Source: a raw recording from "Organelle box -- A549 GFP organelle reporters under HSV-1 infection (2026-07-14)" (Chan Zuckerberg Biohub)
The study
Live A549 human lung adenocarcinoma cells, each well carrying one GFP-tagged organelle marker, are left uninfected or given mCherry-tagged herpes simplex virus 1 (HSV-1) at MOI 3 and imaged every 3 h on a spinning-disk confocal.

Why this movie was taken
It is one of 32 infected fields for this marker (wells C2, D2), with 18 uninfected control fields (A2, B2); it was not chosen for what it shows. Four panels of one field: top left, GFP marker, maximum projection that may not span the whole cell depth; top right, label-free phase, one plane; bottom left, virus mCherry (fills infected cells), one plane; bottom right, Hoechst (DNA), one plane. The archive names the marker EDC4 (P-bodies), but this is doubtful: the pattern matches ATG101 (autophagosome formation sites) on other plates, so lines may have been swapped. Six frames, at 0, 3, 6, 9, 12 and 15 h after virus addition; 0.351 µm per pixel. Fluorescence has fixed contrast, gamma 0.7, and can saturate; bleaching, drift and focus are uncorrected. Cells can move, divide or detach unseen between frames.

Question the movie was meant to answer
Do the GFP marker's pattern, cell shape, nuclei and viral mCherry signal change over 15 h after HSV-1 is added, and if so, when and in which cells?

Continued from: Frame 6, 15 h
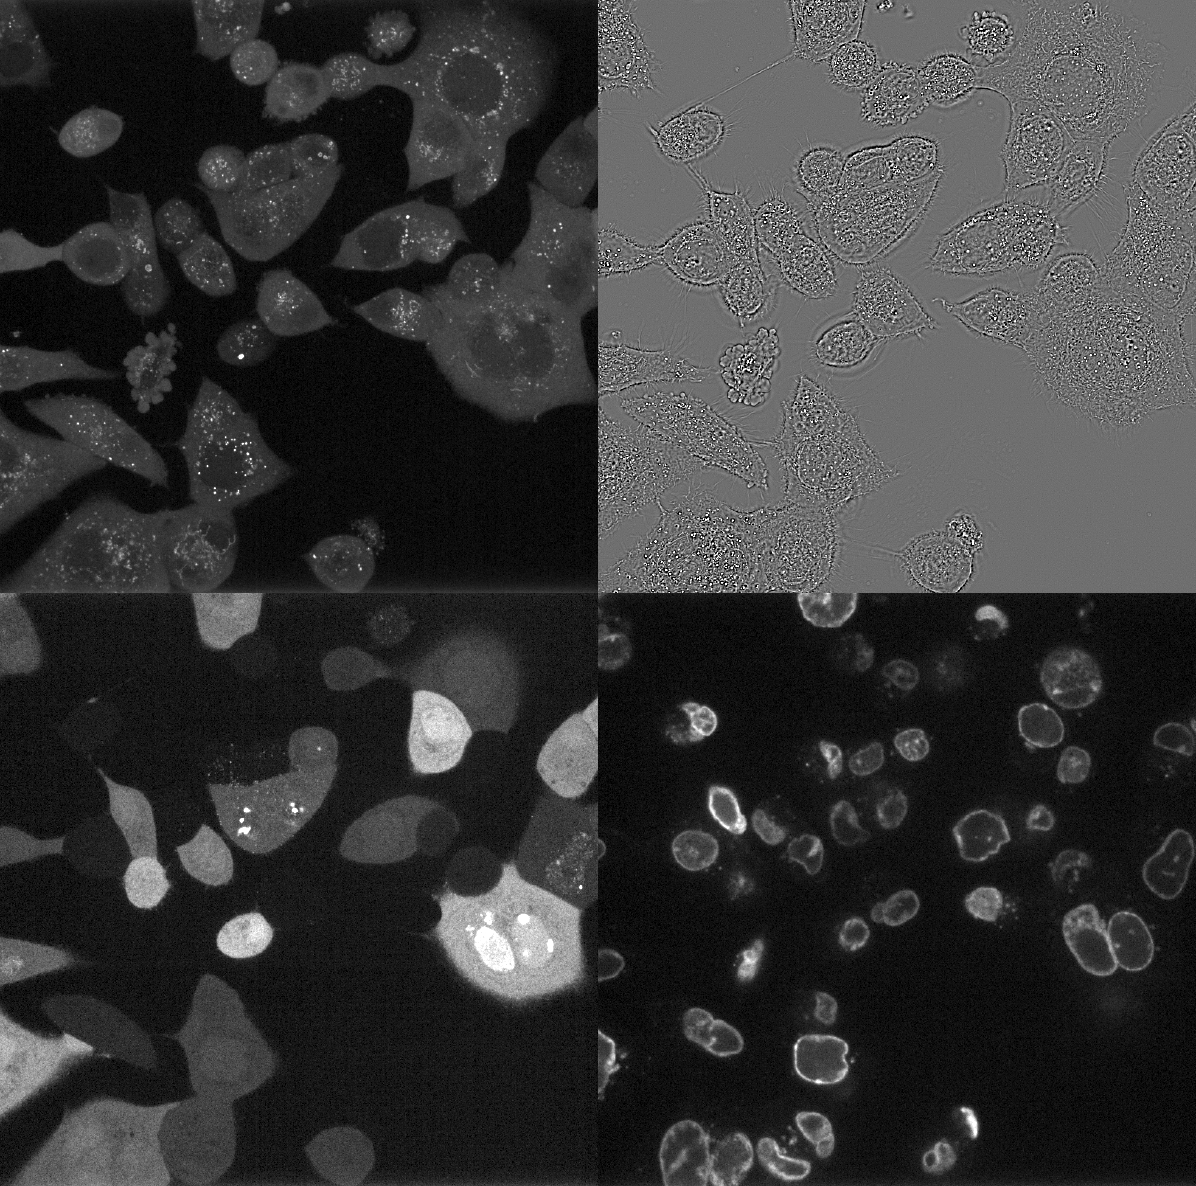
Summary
HSV-1 must deliver its genome to the nucleus before viral genes are expressed and DNA replicates there. At 0–3 h the A549 cells were spread, motile and mCherry-negative, with mostly textured nuclei. Two cells were clearly mCherry-positive at 6 h, with a few more at the detection limit, and one of the large cell's two nuclei had already hollowed. About sixteen cells were positive at 9 h and most by 12 h; intensity was still rising in several at 15 h, so infection looked asynchronous. Nuclei progressively lost interior texture and kept Hoechst at the rim, as expected when replication compartments displace host chromatin (PMC6832731). mCherry domains and foci formed over nuclei in a few cells. The sheet contracted abruptly between 3 and 6 h, mostly before reporter appeared, and covered under half of the field by 12–15 h, although some cells stayed spread or respread. GFP-tagged puncta persisted, with strand-like networks in individual cells, while the cytosolic pool dimmed. One cell that blebbed at 6 h was dividing. Some death preceded or lacked detectable mCherry, and no strongly positive cell visibly lysed.

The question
Largely answered for mCherry, nuclei and shape. mCherry goes from absent at 0–3 h to two clear cells at 6 h and most cells at 12–15 h. Hollow nuclei, absent at 0–3 h, make up about 5 of 39 measured at 6 h and about a third at 12 h, including the low-patch cell, the spindle cell and the two-nucleus cell; the same measure finds none in three uninfected fields but finds them in two other infected fields. Cell cover falls from about 75% at 3 h to 56% at 6 h and under 50% at 12–15 h; the other infected fields also shrink, whereas the uninfected fields spread. Contraction therefore goes with virus exposure, but it includes mCherry-negative cells, so early infection and an effect of the inoculum remain possible. The GFP pattern shows no uniform response: puncta persist, with one intense focus in the bright central cell and strands in the giant cell at 9 h and a lower-edge cell at 12–15 h. Cytosolic GFP drops about 40% here, more than in uninfected fields, so bleaching alone is unlikely, but an infected field in well C2 does not dim. The marker's identity is unresolved.

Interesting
1. Nuclei sharing one cytoplasm progress differently. In the two-nucleus cell, one nucleus is hollow by 6 h while the other stays textured, then gains an mCherry-rich, Hoechst-poor domain beside remaining chromatin (12–15 h). Each nucleus may depend on the genomes it receives; other work finds that only a limited number of incoming genomes start expression in a cell (PMC5138200). The difference is clear, the cause a guess; ICP8 staining with viral-genome FISH would test it.

2. The GFP-tagged protein forms strand-like networks: briefly around the giant cell's nucleus at 9 h, back to puncta by 12 h, and in a lower-edge cell as a meshwork at 12 h and branching strands at 15 h. A cell in another infected field of this well has similar strands at 15 h; clusters and crescents, but no such networks, were seen in the uninfected cells examined closely. This could be recruitment to membranes or an aggregate, and argues weakly against P-bodies. Confidence is moderate for the shape, low for a link to infection. Genotyping the line, DCP1A and LC3 co-staining, and z-stacks would help.

3. mCherry is focal in only a few cells, and small spots lie along and beyond the upper-patch cell's upper border at 9–15 h, over neighbours that are faintly positive at 15 h. They could be virus particles or reporter aggregates, such as some capsid-protein fusions form in nuclei (PMC3432071). Confidence is low; capsid and glycoprotein staining, electron microscopy and faster imaging could separate these and show whether spots reach neighbours.

